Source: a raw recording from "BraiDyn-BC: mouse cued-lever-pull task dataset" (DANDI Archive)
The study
The dataset pairs wide-field calcium imaging of mouse dorsal cortex with behavioural measurements while 25 mice learn, over 15 sessions, to pull a lever after a tone for water. The same mice were also imaged at rest and, under anaesthesia, during sensory stimulation.

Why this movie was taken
It is one resting-state recording of many, not chosen for its content. Head-fixed awake female VG1-GC#99 (VGluT1-Cre::Ai162, GCaMP6s in excitatory neurons, 127 days old), satiated after training day 1; no tones or rewards, lever free to pull. Left panel: blue-excited fluorescence through intact skull, fixed contrast. Right panel: blue minus violet dF/F against each pixel's 25th percentile in this clip, -6.1% (black) to +43.2% (white); brighter means more active; some blood-flow signal remains on vessels. Olfactory bulbs at top, visual cortex at bottom, left hemisphere on left. Population signal, not single cells. 0 to 59.4 s, 199 frames, each averaging 9 raw frames (about 0.3 s); scale not recorded. Lever pulls: 33.4, 33.9, 34.7-35.9, 37.4, 49.0-49.3, 50.4, 51.6, 53.1, 53.6 s; no licks detected. The load sensor reads high (2 or more times session average) at about 30-38 and 48-52 s, mostly below average otherwise.

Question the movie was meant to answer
How does activity across the dorsal cortex vary at rest, and how, if at all, does it relate to spontaneous movement?

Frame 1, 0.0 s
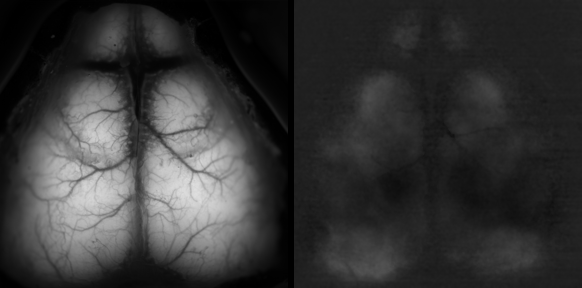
The excitatory neurons of this mouse's dorsal cortex carry GCaMP6s, which brightens when spiking and synaptic input raise their calcium. Seen through intact skull, each patch pools many cells and their processes, weighted toward the upper layers, and the indicator's slow decay smears events over roughly a second. The olfactory bulbs lie in front, then frontal and motor cortex, somatosensory cortex behind and to the side, retrosplenial cortex along the midline, and visual cortex at the back. Callosal fibres and shared thalamic and neuromodulatory input normally tie the hemispheres together, and in other awake mice movement and arousal drive broad cortical activation. With no tones or rewards and a satiated animal, this recording asks how much of that patterning arises spontaneously and how much follows movement.

At the start the cortex is in a low-activity but regionally uneven state. Frontal-motor cortex, posterior visual cortex and the olfactory bulbs sit modestly above their quiet baseline on both sides, while a paired territory in posterior somatosensory and parietal cortex is near or slightly below it. The rough mirror symmetry favours shared drive, although the left visual area is somewhat stronger. No lever pull accompanies this pattern, so it probably reflects resting fluctuation; the thin dark lines following vessels are residual blood-flow signal.

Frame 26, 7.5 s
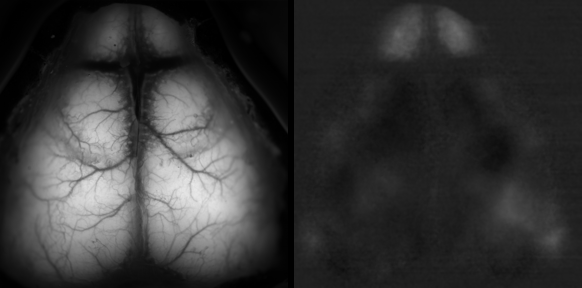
The cortex is switching between a few bilateral activity patterns within a second or two, with no lever pull and no sustained high load reading to account for them. Frontal-motor and visual populations are strong together at 0.9 s (about 14% above baseline) and, after a dip near 1.5-1.8 s, again at 2.4-2.7 s. Lateral somatosensory cortex joins then, as do paired rounded patches behind the motor areas, by position probably hindlimb/trunk or adjoining parietal cortex. By 3.6 s the frontal areas have dropped to or below baseline, leaving these patches standing out although they too are fading. At 4.5 s frontal cortex jumps to about 15% on both sides within one frame; by 5.1 s activity has shifted back to the paired patches and left visual cortex, and frontal cortex is low again by 6.0-6.3 s. This alternation suggests competing resting networks coordinated by callosal or thalamic input, although unmeasured whisking, face or posture movements could also contribute.

Symmetry then weakens: at 7.5 s the strongest cortical activity is in right posterolateral cortex, so local or one-sided input probably adds to the shared drive. Both olfactory bulbs climb, with a dip near 4 s, while cortex quietens, pointing to a separate drive on mitral and tufted cells, perhaps odour or altered sniffing; individual breaths are not resolved.

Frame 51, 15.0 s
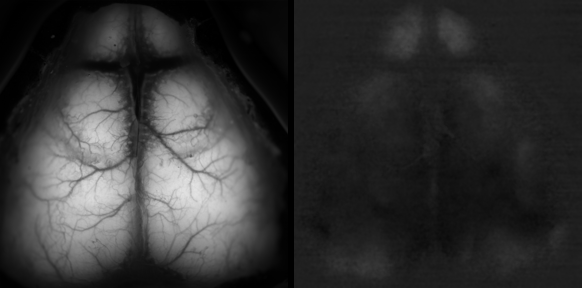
The cortex passes through the same kinds of bilateral pattern again, at strengths similar to before and without a lever pull or sustained high load. Lateral somatosensory populations rise on both sides at 8.7 s while right visual cortex dips. By 9.9 s somatosensory activity has fallen and anterolateral frontal patches appear; frontal-motor cortex then jumps at 10.2 s, visual cortex follows by 10.8 s, and both are still active at 11.4 s. At 12.6 s activity concentrates in paired anterolateral frontal-motor cortex (about 14% above baseline), while the parietal/posterior somatosensory band between it and visual cortex falls about 4% below. This recurring frontal-visual versus parietal opposition strengthens the case for shared bilateral drive, perhaps with local inhibition, though orofacial movement could also recruit these areas. Residual blood-flow signal may deepen the troughs.

The olfactory bulbs decline from 8.7 s, lie below baseline from 10.8 s and recover by 13.8 s, so their drive is not simply a steady climb. A brief change in sniffing is plausible but unmeasured. They do not always oppose cortex: at 8.7 and 13.8 s both are active. By 15.0 s most cortex is quiet again, with weak frontal and visual activity remaining.

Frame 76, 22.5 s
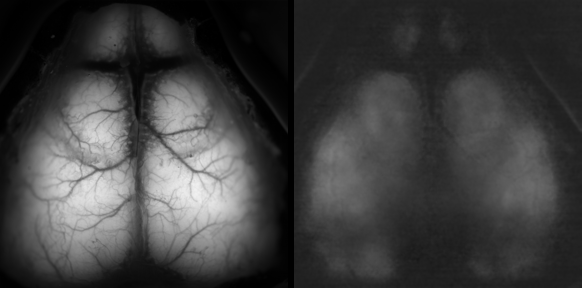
The cortex runs through its two opposing patterns again, with its strongest frontal phase so far and still without a lever pull or sustained high load. After a quiet spell at 16.2 s, parietal and somatosensory populations rise on both sides by 17.4 s. At 18.6 s activity jumps again, extends into midline retrosplenial cortex and peaks in paired posterolateral patches, probably posterior barrel or adjoining association cortex. By 20.1 s the pattern has reversed: anterolateral frontal-motor and visual cortex are active while the parietal-midline territory is low. Visual cortex holds until about 21.0 s and then wanes as frontal-motor activity becomes dominant, peaking at 21.6 s (about 18% above baseline); lateral somatosensory cortex joins at 22.5 s.

The olfactory bulbs peak at 18.6-18.9 s, fall below baseline by 20.1 s and begin recovering at 22.5 s. As at 11.4 s, their trough accompanies frontal-visual activation, suggesting that one state change reaches both, perhaps brief arousal with altered sniffing or whisking. Neither was measured, and residual blood-flow signal could deepen the troughs.

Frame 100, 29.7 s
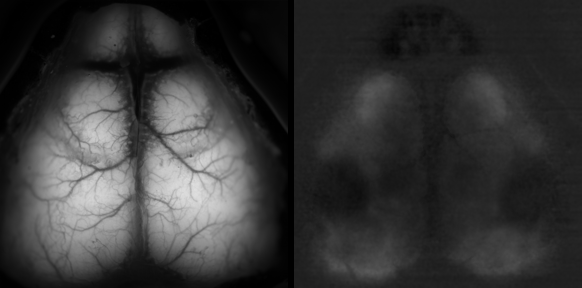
The cortex falls nearly quiet and then restarts from frontal and lateral somatosensory areas. Somatosensory activity persists at 23.7 s, stronger on the right, while frontal cortex drops; by 26.1 s frontal cortex is below baseline though both olfactory bulbs stay active. At 27.3 s frontal-motor cortex and paired lateral somatosensory patches, probably whisker-related, rise while posterior visual and midline cortex dip. From 27.9 s activity spreads broadly and peaks in visual cortex at 28.8 s (about 19% above baseline on the left), leaving frontal-visual activation at 29.7 s. Frontal and visual populations are therefore separable, not one fixed unit.

The lateral somatosensory patches reverse to just below baseline by 29.7 s, perhaps through local inhibition or delayed blood inflow; darker vessels at 28.5 s make some haemodynamic contribution likely. The bulbs decline over about a second and lie below baseline by 28.5 s, a third pairing with frontal-visual activation. The broad rise precedes the high-load period beginning around 30 s, so arousal or movement preparation is possible, but similar patterns earlier had no such sequel.

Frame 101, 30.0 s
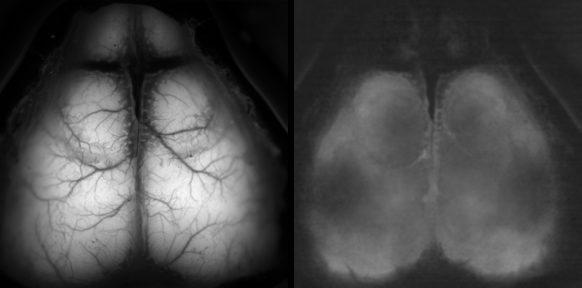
Nearly the whole dorsal cortex switches on together within one 0.3 s frame, as the high-load period begins and more than 3 s before the first lever pull. Excitatory populations rise on both sides in frontal, limb somatosensory, parietal and visual cortex and along the retrosplenial midline, replacing the frontal-visual versus parietal opposition. Such a synchronous rise fits a body movement or postural push with an arousal surge, carried by neuromodulatory and thalamic input plus sensory feedback, as in other awake mice. Cause and consequence cannot be ordered at this sampling.

Visual and anterolateral frontal cortex stand highest partly because they were already active; the largest step, 11-13%, is in the territory behind the motor areas, matched by right visual cortex and exceeding the 7% frontal step. The lateral somatosensory patches, just below baseline before, rise by about 7% and stay lower than their surroundings. The bulbs gain only 3-4%, so most of the new drive is cortical. Neurovascular inflow is normally too slow to explain this jump. Sharp bright vessel edges near the midline may mean a slight shift or vessel change adds to the signal there, but no brain displacement is evident that could produce the smooth rise.

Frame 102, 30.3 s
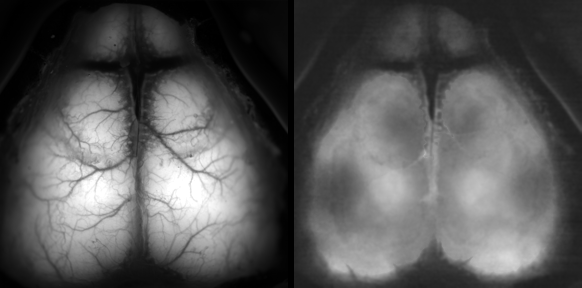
The cortex-wide activation is still building and now shows a clear body-related focus: within 0.3 s a rounded population behind the motor areas reaches about 28% above baseline in each hemisphere, on top of the general rise. By position these paired foci are probably hindlimb/trunk somatosensory cortex, perhaps with adjoining parietal cortex. Together with the rising load reading, that fits a postural push with both sides of the body, driving touch and proprioceptive input through the thalamus, though body movement itself is not shown and motor-to-sensory signals could contribute. The same ground took one of the largest steps at 30.0 s, so the body-related drive began with the general onset rather than after it.

Visual cortex climbs too, more on the right, perhaps through arousal. Medial frontal-motor and lateral, probably whisker, somatosensory cortex rise but still lag, so whisker input is probably not the main drive. The bulbs, barely raised at 30.0 s, now reach about 7%, so the drive is not confined to cortex. The sharp vessel edges near the midline are narrow, so they cannot explain the smooth foci.

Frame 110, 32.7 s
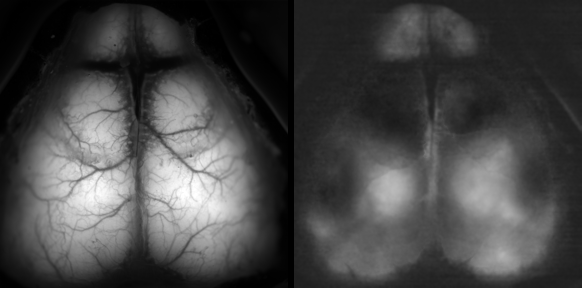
The global activation narrows into sustained limb and trunk somatosensory activity while anterolateral frontal cortex falls back to baseline. By 30.6 s the paired foci strengthen, and the right one spreads toward probable forelimb cortex and into posterolateral association cortex; the left stays compact. Anterolateral frontal cortex has dropped by 31.2 s and is at baseline by 32.1-32.4 s, slightly below it on the left, whereas the right somatosensory territory stays strong (about 37%) until 31.8 s and only fades clearly by 32.7 s; the left focus holds about 33% for as long. That outlasts a single brief event smeared by GCaMP6s, so input probably continues while the load is high, perhaps more from the left body side through crossed pathways. No lever pull has occurred, so pulling cannot explain it.

Right visual cortex also outlasts the frontal response, so arousal or visual input may persist. Lateral, probably whisker, patches sink to near baseline, lower on the left, and stay darker than the cortex around them; inhibition, lower drive or delayed blood inflow could contribute. The bulbs brighten by 31.2 s as frontal cortex falls, again showing separate timing.

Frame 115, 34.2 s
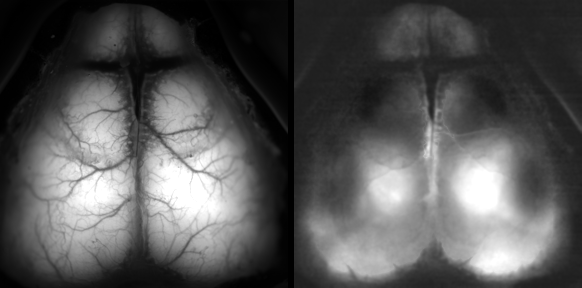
The limb and trunk somatosensory cortex is driven again as the mouse makes its first lever pulls, at 33.4 and 33.9 s. Its paired foci fade to a low point at 33.0-33.3 s, then jump by 33.6 s together with visual cortex on both sides. The right focus keeps climbing to the top of the display range at 34.2 s, while the left strengthens less. Renewed touch and proprioceptive input is likely, more from the left body side if crossed pathways dominate.

Anterolateral frontal-motor cortex stays below baseline, deepest at 33.9 s, so the pulls come without the strong frontal activation seen at 30 s. They may be by-products of whole-body pushing rather than deliberate forelimb actions, although deep-layer motor output could be missed and blood inflow may deepen the trough. The lateral, probably whisker, patches begin recovering by 34.2 s, while the bulbs fade after 33.3 s. Sharper vessel edges suggest slight brain displacement, consistent with movement, but cannot produce the smooth foci.

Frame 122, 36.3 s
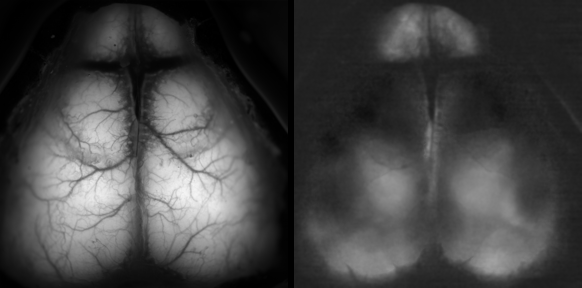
The limb and trunk somatosensory cortex peaks, then winds down around a longer lever displacement (34.7-35.9 s), with the two hemispheres decaying on different schedules. The right focus is strongest around 34.5 s, before that pull, and is already falling during it; the left peaks at 34.5-34.8 s at a lower level and fades more slowly, so the pair is equal by 36.0 s. Input probably shifts from mainly the left body side toward both, perhaps as the mouse redistributes its push. Both drop sharply by 36.3 s, just after release, though load is still high, so these areas do not simply track load.

Right visual cortex fades early, while a posterolateral extension of the right focus persists, perhaps association cortex or posterior barrel cortex. Anterolateral frontal cortex rises only 2-4% above baseline during the pull before sinking again, so even a sustained pull occurs without strong activation there. The lateral, probably whisker, patches recover to about 10% by 34.5-35.1 s, still below their surroundings, and then fall with the rest. The bulbs begin to brighten at 34.8 s while the foci are still near their peak and are strongest at 36.0 s (16-20%), perhaps with altered sniffing.

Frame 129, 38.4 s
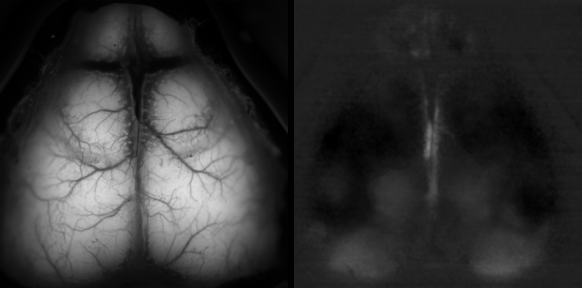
The frontal and lateral somatosensory cortex falls well below baseline on both sides, then rebounds around the next lever pull (37.4 s). The trough deepens from 36.3 s to the display floor by 36.9 s, while visual cortex and the fading limb/trunk foci stay above baseline. By 37.2 s anterolateral frontal cortex is modestly active again, and right visual cortex strengthens. Such a bilateral swing suggests a brief shared loss of excitatory drive, then its return. Delayed blood inflow could deepen the trough, but a rebound within one frame is faster than blood flow normally changes. Unlike the earlier pulls, this one comes with frontal recruitment, though sampling cannot say which came first.

The limb/trunk foci recover from about 6% to 17% by 37.5 s, the left more compact, perhaps from renewed body input. By 38.4 s they are faint and frontal-lateral cortex has dipped again, leaving weak visual activity as the high-load period ends. The bulbs collapse with the limb foci and the frontal trough, from 16-20% at 36.0 s to about 1% by 36.9 s, and are already rising slightly during the frontal rebound, so here they follow the fading of the body-related state rather than opposing frontal cortex. Persistently bright midline vessel edges suggest a residual shift or blood-flow change.

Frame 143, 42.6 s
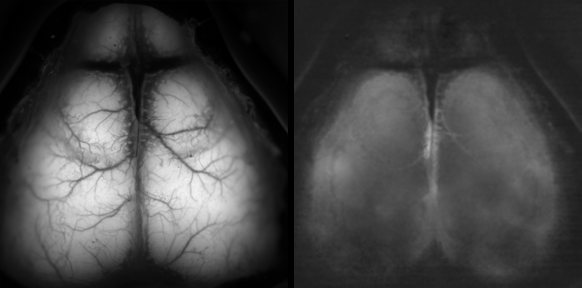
With the high-load period over, the cortex returns to resting alternation, then builds a broad activation from the front, with no lever pull. Anterolateral frontal populations recover on both sides by 39.0 s while the lateral somatosensory trough lingers, then flash to about 15% above baseline at 39.6 s and drop to about 5% in the next frame. By 40.5-41.1 s frontal-motor, lateral somatosensory and bulb activity rise together, while visual cortex dips at 40.5 s. The bulbs drop below baseline at 42.0 s as frontal-motor cortex and paired lateral patches, probably face or whisker cortex, stay active and posterior cortex is quiet. My earlier pairing of bulb troughs with frontal-visual activation therefore does not require visual cortex.

By 42.6 s activity spans most of both hemispheres, including the retrosplenial midline, and is strongest in frontal and left lateral somatosensory cortex. Unlike at 30 s, visual cortex contributes little and distinct limb/trunk foci are absent, so widespread activation need not involve a postural push. Whisking, facial movement or arousal could drive it, but none was measured.

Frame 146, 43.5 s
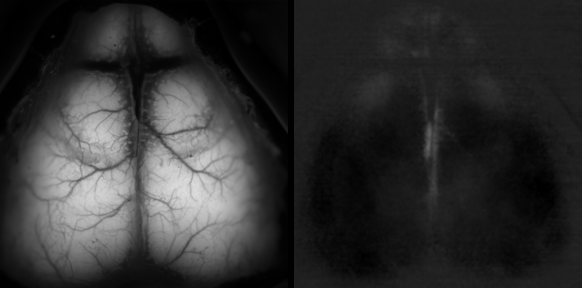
The broad activation collapses within one 0.3 s frame, and the cortex falls into a bilateral trough with no lever pull or sustained high load. By 42.9 s most frontal and midline activity has gone, while lateral, probably face or whisker, patches linger, more strongly on the left. They fade by 43.2 s, when paired anterolateral frontal populations stand out. By 43.5 s lateral somatosensory cortex lies about 4% below baseline and medial frontal-motor cortex about 2%, leaving weak anterolateral frontal activity. The bulbs stay within a few percent of baseline throughout, taking little part in the swing.

This symmetric sequence suggests withdrawal of shared drive, perhaps with local inhibition; delayed blood inflow may deepen the lateral trough. The drop, about three quarters of the frontal signal in 0.3 s, outpaces the usual GCaMP6s half-decay of about 0.4-0.5 s in cortical neurons (PMC4177405), so some of the peak or the fall may not be calcium decay. Brain displacement is not evident, and the faint tissue-border lines at 42.6 s are no brighter than expected from light scattered by the active cortex. The frontal flash at 39.6 s fell just as fast.

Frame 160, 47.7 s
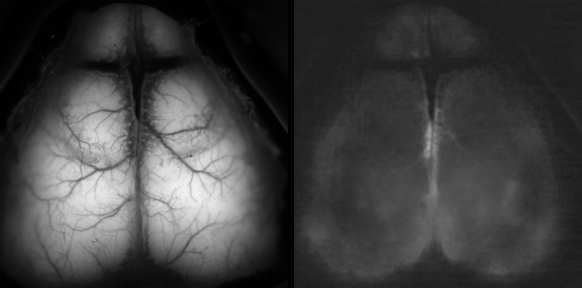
The cortex swings from a deep trough into a strong frontal activation, which then gives way to weaker, broader activity just before the second high-load period (about 48 s) and over a second before the next lever pull. Frontal and lateral populations stay low at 44.1 s. By 45.0-45.6 s posterior retrosplenial cortex rises along the midline (about 8-9%) and the bulbs brighten slightly, while frontal-motor cortex stays low. This separates retrosplenial drive from frontal drive.

Frontal and anterior lateral cortex sink further at 45.9-46.2 s. Frontal-motor cortex then flashes to about 8% at 46.5 s, drops below baseline, and rises to about 17% on both sides at 47.1 s, extending into lateral somatosensory cortex, while visual cortex stays below baseline and the bulbs near it. By 47.7 s the frontal peak has faded, and visual, parietal, retrosplenial and bulb activity has risen modestly, including 8% at the paired limb/trunk sites. The rebound could reflect movement preparation, facial movement or arousal, but the similar frontal rise at 40.5-42.0 s had no high-load sequel. Any brain displacement at 47.1 s is too small to account for a rise of this size.

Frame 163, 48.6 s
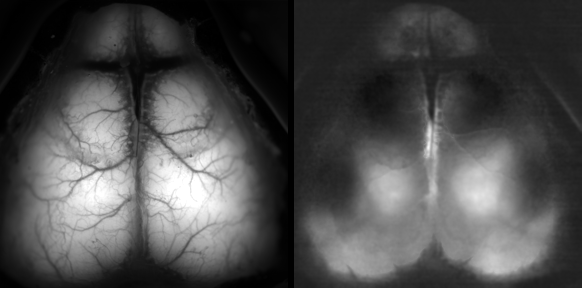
The limb and trunk somatosensory cortex is driven again as the second high-load period begins, about a second before the next lever pull (49.0 s). Its paired foci reach about 15% above baseline at 48.0 s, 20% by 48.3 s and 28-32% at 48.6 s, the right one larger and reaching toward probable forelimb cortex. The same sites and right bias as in the first episode support a repeated postural push, felt more from the left body side, with pulling a later by-product.

The order differs from 30 s: the foci build over several frames without a cortex-wide onset, and visual cortex climbs most by 48.6 s, so global activation is not required. Anterolateral frontal cortex returns to baseline by 48.3 s and slips slightly below it by 48.6 s, while lateral, probably whisker, patches stay close to baseline and darker than their surroundings, perhaps through inhibition or lost drive. Delayed blood inflow may contribute, but both foci also brighten in raw fluorescence, which supports real calcium there. The bulbs peak near 48.3 s.

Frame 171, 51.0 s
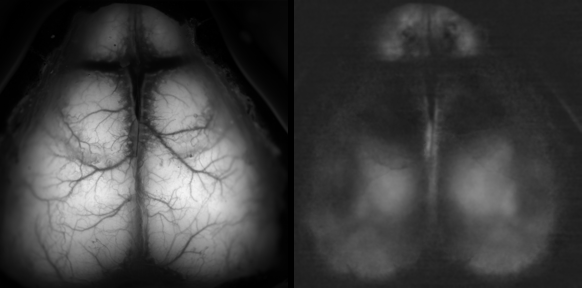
The limb and trunk somatosensory cortex reaches its second peak, then winds down before the high-load period ends. Both foci strengthen through the 49.0-49.3 s lever displacement, and the right one is largest and brightest at 49.8 s, after release. In the first episode the right focus peaked before the long pull, so its timing is not locked to the lever. Continued body input, still biased to the left side, is likelier. The 50.4 s pull falls during the decline and brings no visible re-drive, which again suggests pulls are by-products.

Anterolateral frontal cortex is lowest at 48.9-49.2 s, about 4% below baseline around the pull, and is just above baseline from 49.8 s without strong activation. Lateral cortex around the probable whisker patches rises then too, while visual cortex holds until 49.8 s and fades afterwards. The bulbs brighten from 50.1 s as cortex wanes. By 51.0 s most of cortex has dropped together within one frame, suggesting loss of shared drive; settling of the brain or blood-flow change may exaggerate it.

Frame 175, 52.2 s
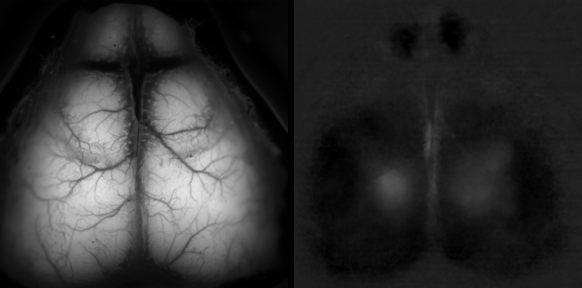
The limb and trunk somatosensory cortex loses its right bias as the second high-load period ends. Both foci fade until 51.6 s, when the lever is pulled; by 51.9 s a compact left focus and a smaller patch at the probable right forelimb edge brighten. The left then remains the strongest cortical focus at 52.2 s while the right fades. As in the first episode, the left outlasts the right, perhaps because body input shifts toward the right side during a final postural adjustment. This modest re-drive leaves room for pull-related feedback, so my by-product reading may not fit every pull.

Anterolateral frontal cortex plunges to the display floor at 51.3 s and is 2-3% above baseline at 51.6 s, without strong activation. The bulbs fall with the limb foci and that plunge, to about 1% by 51.3 s, then sink below baseline as frontal cortex rebounds. Fading limb foci, falling bulbs, a frontal plunge and a one-frame rebound at a pull repeat the sequence around the 37.4 s pull, suggesting a recurring exit from the body-related state. Low activity then involves lateral somatosensory cortex and, by 52.2 s, visual cortex, consistent with regionally staggered loss of drive; delayed blood inflow may deepen it.

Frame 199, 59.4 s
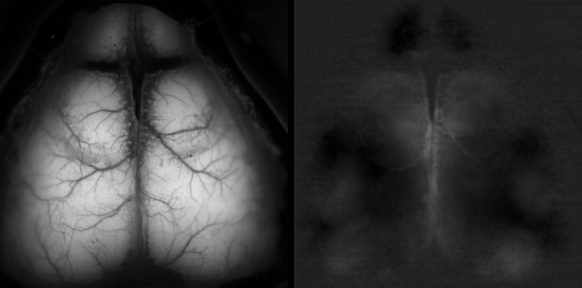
With the last pulls (53.1 and 53.6 s), the cortex leaves its limb/trunk state and returns to resting alternation. Anterolateral frontal cortex flashes to about 10-11% at 52.8 and 53.7 s, close to the two pulls, falling to a few percent by the next frame each time. The left focus persists at 53.4 s, outlasting the high-load period, and is faint by 54.6 s. Medial frontal-motor bands, retrosplenial cortex and paired posterolateral ovals are then active together, while patches just in front of the ovals stay suppressed. The ovals cover the lateral patches that stayed low during the high-load periods, supporting whisker barrel cortex there; the patches in front are probably face or mouth cortex.

Frontal activity shifts anterolaterally by 55.8 s, with lateral somatosensory cortex and a faint left limb focus, and becomes broad by 56.7-57.0 s. By 58.2 s most cortex is low; at 59.4 s weak frontal-motor and right-biased visual activity accompanies a bulb trough. The bulbs lie below baseline through most of 52-57 s whether frontal cortex is low or high, so they do not mirror it.

Overall, bilateral patterns arise without pulls, whereas strong limb/trunk activation accompanies both high-load episodes, suggesting body effort matters more than lever pulling. Two episodes cannot establish cause.

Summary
Excitatory populations of the dorsal cortex shift together between a few mostly bilateral patterns, probably through callosal, thalamic and neuromodulatory drive. Until about 30 s, with no pulls, frontal-motor and visual cortex alternated with parietal and somatosensory cortex (for example 2.7-3.6, 12.6, 18.6 and 20.1 s), but frontal and visual areas could also separate. At 30.0 s, as high load began, most of the cortex rose within one 0.3 s frame, including paired sites that by position are hindlimb/trunk somatosensory cortex. Activity then narrowed to these foci (33-38% above baseline) while anterolateral frontal cortex fell back to about baseline. The foci were re-driven at 33.6 s, peaked around 34.5 s and faded by 38.4 s. Resting alternation returned, with brief frontal flashes and broad rises near 39.6, 42.6 and 47.1 s. From 47.7 s the limb/trunk foci built again, this time without a cortex-wide onset, and peaked near 49.8 s. The left focus lasted to 53.4 s; by 59.4 s only weak frontal and right-biased visual activity remained. The olfactory bulbs rose in both high-load periods and otherwise often followed their own schedule.

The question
The movie answers this partly. It clearly shows that resting activity varies as recurring, largely symmetric patterns that need no lever pull (0.0, 12.6, 20.1, 29.7 s). Strong limb/trunk activation accompanied both high-load periods (30.3-36.3 and 48.6-51.0 s) and began before the first pull of each, so it relates better to body effort than to pulling. Another resting recording of this mouse, from the day before, supports this: a high-load spell without any pull gave the same paired foci, up to about 35%, with frontal cortex near or below baseline. Activity did not track load exactly, falling at 36.3 s while load was high, and pull responses varied: modest re-drive near 51.6 s, none visible at 50.4 s. Cause is still not established: limb cortex also carries information about upcoming lever pulls in other mice (PMC9671502). Unmeasured whisking, facial movement and sniffing could explain some "resting" patterns. Brain displacement was too slight to explain the broad rises; blood flow remains a partial confound.

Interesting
1. The right limb/trunk focus rose higher, and spread further toward forelimb cortex, in each surge (30.6-32.4, 33.6-35.4, 48.3-50.1 s), while the left outlasted it in both episodes. The mouse may push first with its left side, then shift its weight. The asymmetry is modest in the first decay and clear in the second; the explanation is a guess. Paw-specific force sensors and video would test it.

2. Anterolateral frontal cortex stayed within about 4% of baseline during most limb/trunk activation, including the long pull (34.7-35.9 s), and plunged only as the foci faded (36.9, 51.3 s). This could be inhibition, lost drive or blood inflow, and deep-layer motor output could be missed. At other times it flashed for about 0.3 s (39.6, 47.1, 52.8, 53.7 s), falling faster than GCaMP6s usually does. Facial movement is one explanation; brief interictal-like events, reported in some GCaMP6 mouse lines (PMC5604087), are a remote one. Layer-resolved electrophysiology with face video could separate these.

3. Bulb troughs accompanied frontal activation before 30 s (11.4, 20.1, 29.7 s) and at 42.0 s, but the pairing broke down: the bulbs fell together with frontal cortex at 36.3-36.9 and 51.0-51.3 s and stayed low from 51.6 to 55.8 s as frontal cortex rose and fell. They were brightest late in the first effort (36.0 s). Sniffing may change with both arousal and effort; simultaneous respiration, pupil and whisker recordings, with odour flow controlled, would test it.

